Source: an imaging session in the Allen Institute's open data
# Layer 6 feedback in a running mouse: most cells report the stripes, and a few report their absence

The neurons through which visual cortex talks back to the thalamus have a reputation for silence. In anaesthetised mice they may fire only one or two spikes over several showings of a stimulus. In the mouse described here, which ran almost without a pause for an hour, they were anything but silent. Three quarters of those recorded answered drifting stripes, and did so on nearly every showing of their favourite. They signalled orientation at 5% contrast, and their summed response was largest for the fastest motions offered.

Scattered among them was a smaller group that did the opposite. These cells were active in front of an empty grey screen and were turned down by stripes, along nearly the same contrast curve that turned their neighbours up. Some feedback cells were therefore active with or without a pattern to see. The picture on the screen decided which ones.

## The cells and the experiment

Visual signals reach the primary visual cortex through the lateral geniculate nucleus of the thalamus. Corticothalamic pyramidal cells in layer 6 send the return projection. Other work shows that such cells supply roughly 30 to 50% of the synapses in primary sensory thalamic nuclei. They excite relay cells directly and inhibit them through the thalamic reticular nucleus. In the whisker system, the net effect switches from suppression to enhancement as their firing and synchrony change (Dimwamwa et al., 2024). They also recruit interneurons that inhibit the cortex above them (Bortone et al., 2014). What the pathway does thus depends on how many of its cells are active, and when.

In this Allen Institute session, a female mouse nearly seven months old expressed the calcium indicator jGCaMP8s in the Ntsr1-Cre line, which labels these cells. A two-photon microscope followed 497 of them, 14 times a second, in a patch of primary visual cortex 400 µm across. The nominal depths were 398, 437 and 477 µm, shallow for layer 6. Cell bodies were sparse at the first depth and crowded at the other two, so the sample probably comes from the top of the layer. The cells' identity rests on the genetic label.

The mouse had no task. It watched gratings, coarse stripes of 0.04 cycles per degree, drift in eight directions for two seconds each, with one second of grey between. One series varied contrast from 5 to 80% at a drift rate of one cycle per second (1 Hz). Another varied the rate from 1 to 15 Hz at 80% contrast. Both were repeated after six minutes of grey, giving 1,120 trials, of which 24 were blank. The logged stimulus times ran one second late, and all timings here allow for that.

The mouse was moving for more than 99% of the session, at a median of 19 cm/s, and covered about 700 metres. Everything below therefore describes a running animal. Responses are given as percentage changes in a cell's fluorescence after subtracting the background glow, an indirect measure of firing.

## Two groups take turns

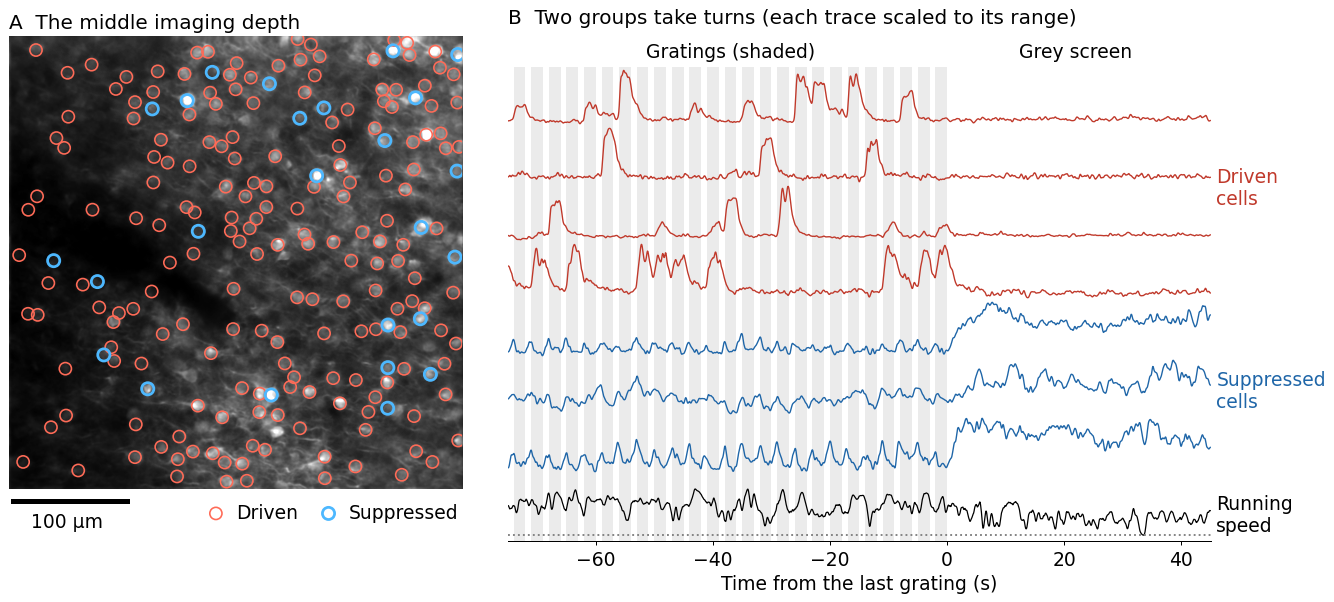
**1. Most cells are strongly and dependably driven.** Gratings drove 383 of the 497 cells (77%). This means that the grating a cell liked best in one half-hour also beat blank trials in the other, and raised its fluorescence by at least 15%. With stimulus labels shifted to the wrong trials, only two cells passed the same statistical test. The median driven cell nearly doubled its fluorescence, rising by 94%, and driven cells answered 96% of the showings of their best grating. Without a stimulus most were quiet, as the red example traces show. During the long grey period, 70% of them spent less than 1% of the time above half their best response, although the mouse kept running.

The cells were sharply selective for orientation. Turning the stripes by 45° cut the median response to 16% of its peak, and turning them by 90° cut it to 2%. They cared much less about which way the stripes moved. The opposite direction still gave 64%, and only 17% of driven cells favoured one direction by more than three to one. Preferences formed no map: neighbours within 25 µm differed by 46° on average, where chance is 45°. Any one strong grating brought about a third of the driven cells above a quarter of their best response.

Under anaesthesia, Vélez-Fort et al. (2014) found corticothalamic cells firing at about 0.1 spikes per second, with exquisite tuning for both orientation and direction. The orientation tuning is here too, but the sparseness and strong direction preference are not. One possible reason is that wakefulness and running bring the cells closer to threshold, so that weaker inputs, including those from the opposite direction, now produce spikes. This session has no resting period with which to test that, and the earlier study also differed in sampling deeper cells, with electrodes. Cells that never fired may have gone undetected here, so 77% could overstate the true share. It was, however, similar among the dimmest and brightest thirds of the cells (73% and 79%).

**2. About one cell in eight is active on grey and suppressed by stripes.** Sixty-two cells (12%) were not driven and instead fell below their blank-trial level during strong gratings. Their suppression was broad: 49 of them fell for all eight directions. It reached half its depth in about 0.4 seconds, and the cells rebounded in each one-second gap, as the blue traces show. When the gratings stopped, the group rose and stayed up through the six minutes of grey. These cells made up 15 of the 25 brightest cells on grey, but only 5 of the 25 brightest during strong gratings. They occurred at all three depths, mixed in with the driven cells. The boundary between the groups was not sharp: 52 cells fitted neither, and 17 driven cells were excited by their favourite grating yet suppressed by strong gratings on average.

Apparent suppression can be an artefact of subtracting the glow of the surrounding dendrites and axons, the neuropil. Yet 37 of the 62 dimmed with nothing subtracted, even though the neuropil was brightening. The true share is therefore probably between 7 and 12%. The effect also repeated: of 63 cells picked as suppressed in the first half-hour, 62 were again below blank in the second.

Stimulus-suppressed corticothalamic cells have been described before (Augustinaite and Kuhn, 2020), although a survey of this mouse line with a less sensitive indicator found suppression rare (Millman et al., 2020). The probable mechanism is a steady excitatory drive, overridden by inhibition that pools all orientations. Whether these cells are a separate type, or ordinary cells whose preferred stimulus was never shown, remains open.

## Contrast moves the two groups in opposite directions

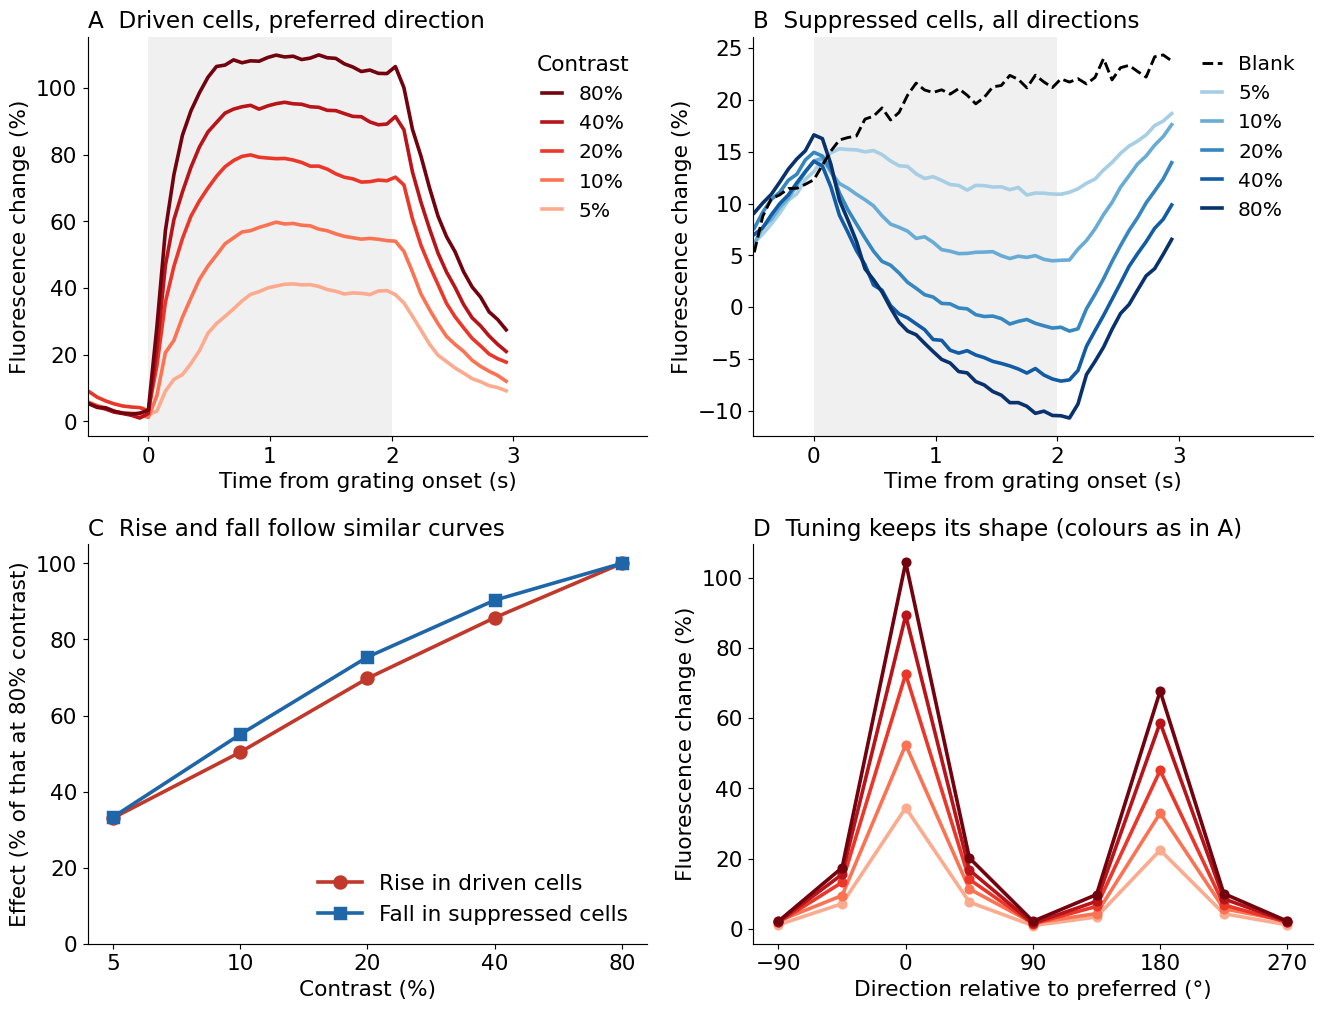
**3. Faint stripes are enough, and each doubling of contrast adds a similar step.** At 5% contrast, the 328 cells that responded well at 1 Hz already gave 33% of their response to 80% contrast. At 10, 20 and 40% contrast they gave 50, 70 and 86%. Their average output thus followed the logarithm of contrast over a sixteenfold range. The typical cell reached half its maximum at about 11% contrast, and about 20 driven cells responded best at 20% or below.

Even at 5%, two thirds of the driven cells (255 of 383) distinguished their preferred grating from one at right angles. The population pattern on a single 5% trial identified which of the eight directions had been shown in 103 of 112 trials (92%), judged against patterns from the other half-hour. From 20% contrast upward it made no errors. Faint stripes did take longer to register: the calcium signal reached half height in 0.42 seconds at 5%, against 0.14 seconds at 80%.

Contrast scaled the tuning curve without widening it. The opposite direction gave 65% of the preferred response at both the lowest and the highest contrast, and the 45° flanks stayed near 20%. This argues against a saturating indicator as the source of the compressed contrast curve, since saturation would flatten the peak and spare the flanks. The behaviour fits normalisation, in which each cell's tuned input is divided by the pooled activity around it. Some of the compression is probably inherited from the retina and thalamus.

The suppressed cells traced almost the same curve upside down. Across the five contrasts their fall was 33, 55, 75, 90 and 100% of its full size. Among the 37 clearest cells, that shape hardly changed whether or not the neuropil was subtracted. One tempting explanation is that the driven cells recruit the interneurons that silence the suppressed ones. Another is that both groups follow a common input. Across repeats of the same grating the two groups fluctuated together (correlation +0.39), but so did the neuropil and the cells in neither group. This fluctuation of the whole field, perhaps arousal or image brightness, could hide any direct opposition, so both explanations remain open.

## The population responds strongly to very fast motion

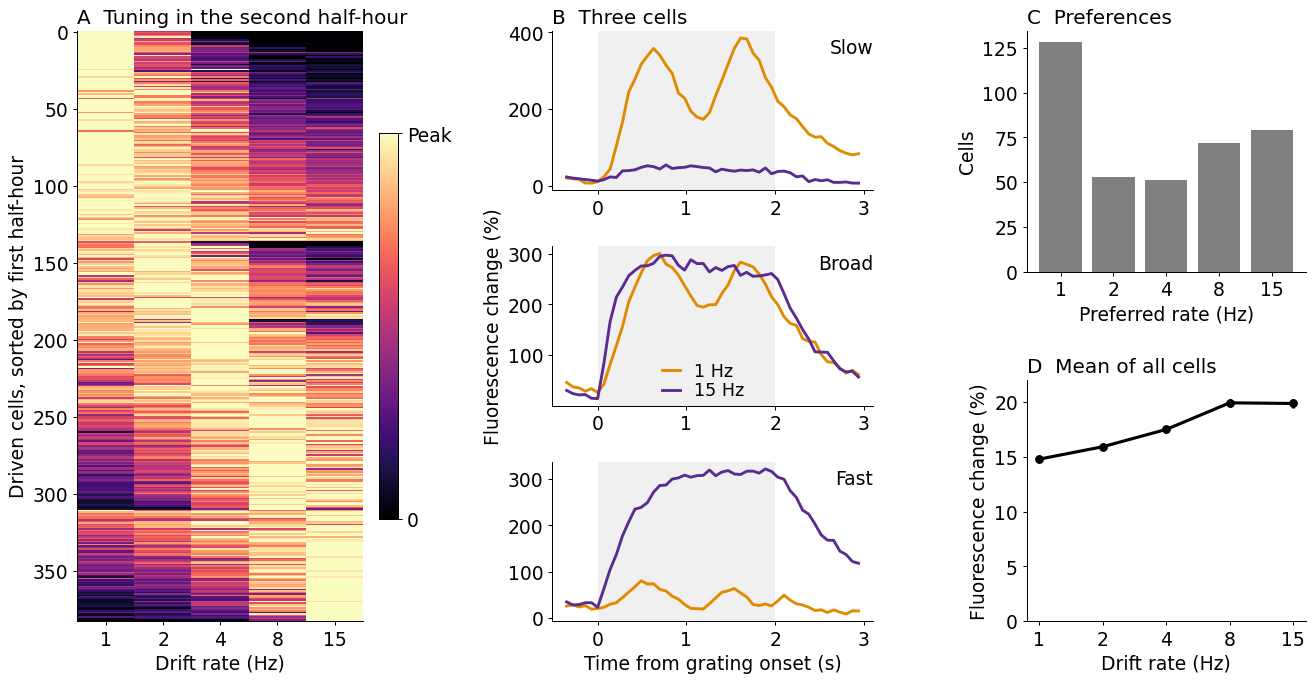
**4. The summed response is largest at 8 to 15 Hz.** At 15 Hz the stripes sweep across the visual field at 375 degrees per second. The mean response of all cells was nevertheless a third larger there than at 1 Hz, at 20% against 15%. This advantage built up during the grating, from only 4% in the first half-second to about 50% in the final second. Of the driven cells, 39% preferred 8 or 15 Hz, and 68% gave more than half their peak response at 15 Hz. For comparison, visual cortical neurons in anaesthetised mice typically peak near 2.8 Hz and fall to half by 7.7 Hz (Camillo et al., 2020).

This was not a uniform taste for speed. The commonest single preference was 1 Hz, held by a third of the driven cells. At 15 Hz, 69 cells gave less than a quarter of their peak, while 41 others were equally unmoved by 1 Hz. Most lay in between, forming a continuum; the pile-ups at either end of the histogram partly reflect the limits of the range tested. Each cell kept its place on that continuum, with a correlation of 0.98 between the two half-hours. Slow and fast cells were equally sharp for orientation and were not sorted by depth.

Fast motion won in the sum because the cells preferring it gave larger signals, a median of 133% against 84% for cells preferring 1 or 2 Hz. With every cell weighted equally, the average tuning was nearly flat and dipped slightly at 15 Hz. Averaged over the grating, the neuropil was also flat across rates, so it cannot have supplied the rise. The advantage of 15 Hz was about the same on slower and faster running trials.

Running is known to enhance thalamic responses to high drift rates (Aydın et al., 2018), and these cells may inherit that emphasis. As a guess, the spread of preferences reflects different mixtures of sustained and transient thalamic signals, arriving directly or through other cortical cells.

**5. The cells follow individual stripes.** At 1 Hz, many cells rose and fell once for each passing stripe, as in the examples above. This locking was significant in 85% of the 335 cells with a clear response at that rate. The ripple typically swung about 30% above and below the mean response. Even at 4 Hz, where the slow calcium signal smooths most of it away, 53% of responding cells showed it.

Each cell peaked at its own point in the cycle, and that point repeated between the two stimulus series to a median of 11° out of 360°. Across cells, the peaks were spread evenly around the cycle, which stray screen light or a shared movement would not produce. Allowing for the slow decay of calcium, roughly half the cells rippled deeply enough to resemble simple cells, whose receptive fields have separate light-preferring and dark-preferring zones. The population therefore retains information about where the light and dark bars are, as well as their tilt. Because the cells peak at different moments, a thalamic neuron pooling many of them at random would receive a steady signal, while one sampling a few would receive a rhythmic one.

## Preferences hold while strength shifts

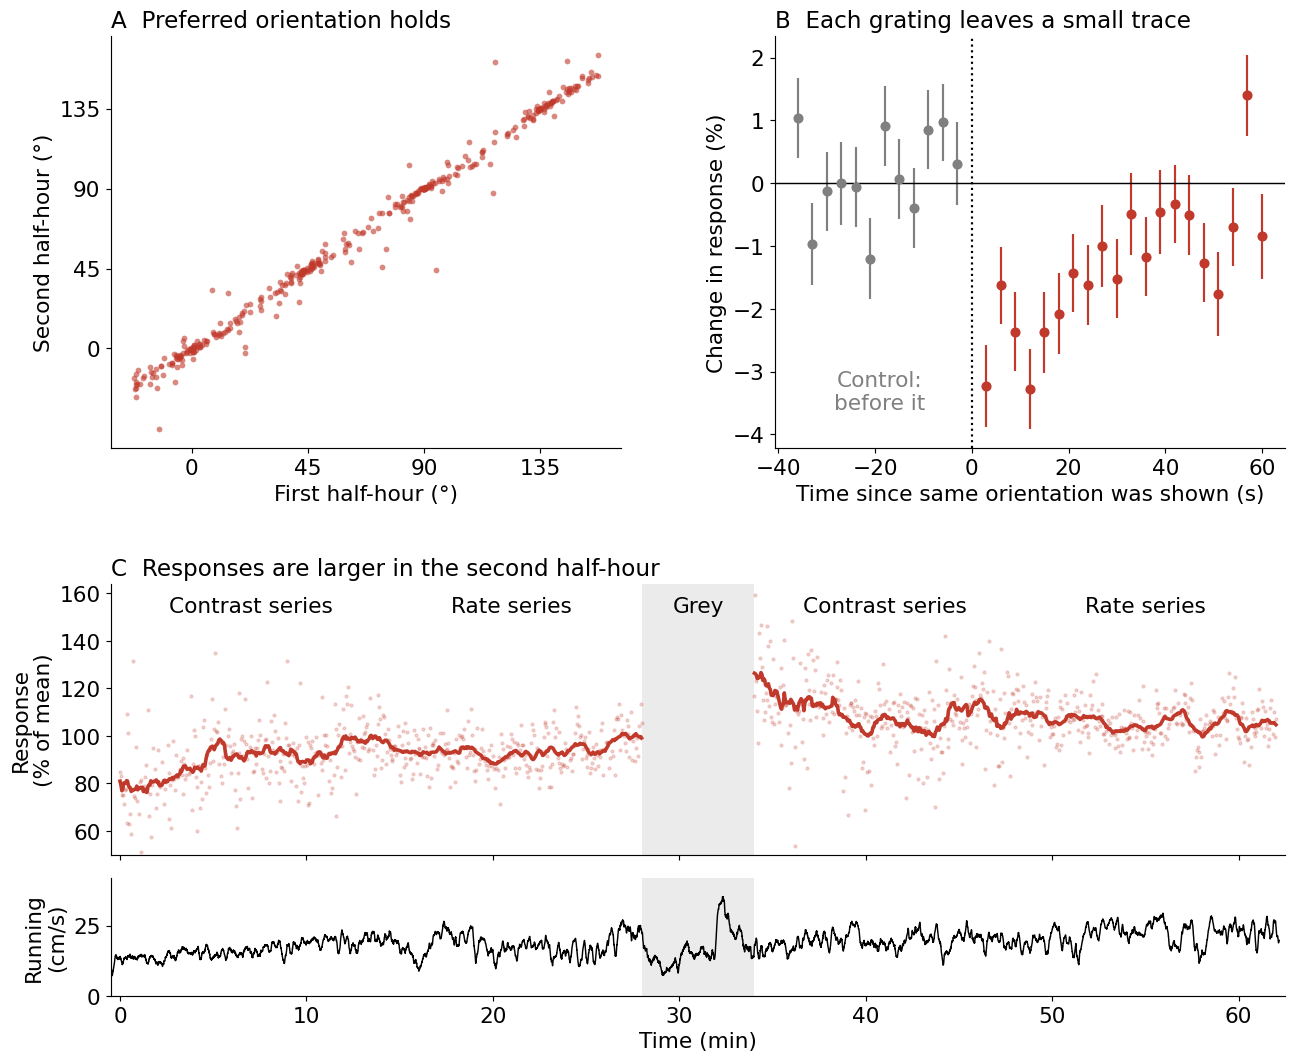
**6. Tuning barely moves, and each grating leaves a small, lasting trace.** Between the two half-hours, preferred orientation shifted by a median of 1.3°, and by less than 15° in 97% of driven cells. The coarse 45° spacing of the stimuli flatters that precision, but the full pattern of responses across directions, contrasts and rates agreed too. Its median correlation was 0.96 between halves. Alternate trials gave 0.98, which leaves room for only slight drift.

During its best grating, a cell's calcium rarely faded. It was a median 7% higher in the last half-second than between 0.5 and 1 second, and only 4% of cells lost more than a quarter. The time course depended on drift rate, however. At 1 Hz the driven cells' summed signal slipped by about a tenth and the neuropil's by about a third, whereas at 8 and 15 Hz the cells' signal climbed by a further 15%. Steady calcium does not prove steady firing, because calcium accumulates. Spike estimates from the same traces fell by about half from the first second to the next, so the amount of fast adaptation is uncertain.

Across trials there was a clear, small memory. A strong grating lowered the response to the next one of the same orientation by about 3%, relative to other preceding stimuli. The loss was still 2.4% after 6 to 15 seconds and 1.5% after 18 to 30 seconds. Gratings yet to be shown had no such effect (0.1%), as expected if the memory is real. A slow potassium current in recently active cells, or depression of their input synapses, could each produce it.

**7. An hour of stimulation does not wear the cells down.** Responses to identical gratings were 10 to 17% larger in the second half-hour than in the first. Running speed explains little of this. An extra 10 cm/s added only about 3% to a response, and the mouse sped up by just 3.4 cm/s between halves. The focal plane moved by only 2 to 3 µm. The whole image did brighten by about 15% over the session, however, and the cell bodies brightened more. The gain is 17% relative to image brightness, as plotted, but 10% relative to each cell's own resting fluorescence, so a slow change in the tissue or the indicator may contribute.

The six minutes of grey left a more specific mark. In the first minute afterwards, responses were 16% above the level at which they later settled, although the mouse was running more slowly. Over the first two minutes the gain went almost entirely to faint gratings: 20% at contrasts of 5 and 10%, against 2% at 40 and 80%, from 17 trials each. That is what recovery from contrast adaptation should look like, with a rested circuit becoming more sensitive without raising its ceiling. But the pause happened only once, and the opening minutes of the session, which also followed a period without gratings, gave the weakest responses of all. Arousal is a real alternative, and no pupil or eye measurements were available to test it.

## What the thalamus would hear

In this one running mouse, these layer 6 cells carried a detailed and repeatable description of the stimulus. Which cells were active specified orientation and drift rate. Their summed response grew with the logarithm of contrast, and the timing of their peaks followed the position of the stripes. Changes in running speed and the preceding few gratings adjusted response strength by only a few percent, although faint stripes gained about a fifth after the long pause. When the screen went blank, activity passed to a smaller group of cells.

What this does to the thalamus was not measured. If the effect of feedback changes sign with its strength in vision, as it does in the whisker system, then a few steadily active cells and a large, tuned population could act quite differently. One guess is that the suppressed cells set the thalamus's readiness while there is nothing to see, and that the driven cells take over to shape particular signals once a pattern appears. Tracing the two groups' axons, and watching the same cells while the mouse stands still, would test that idea.

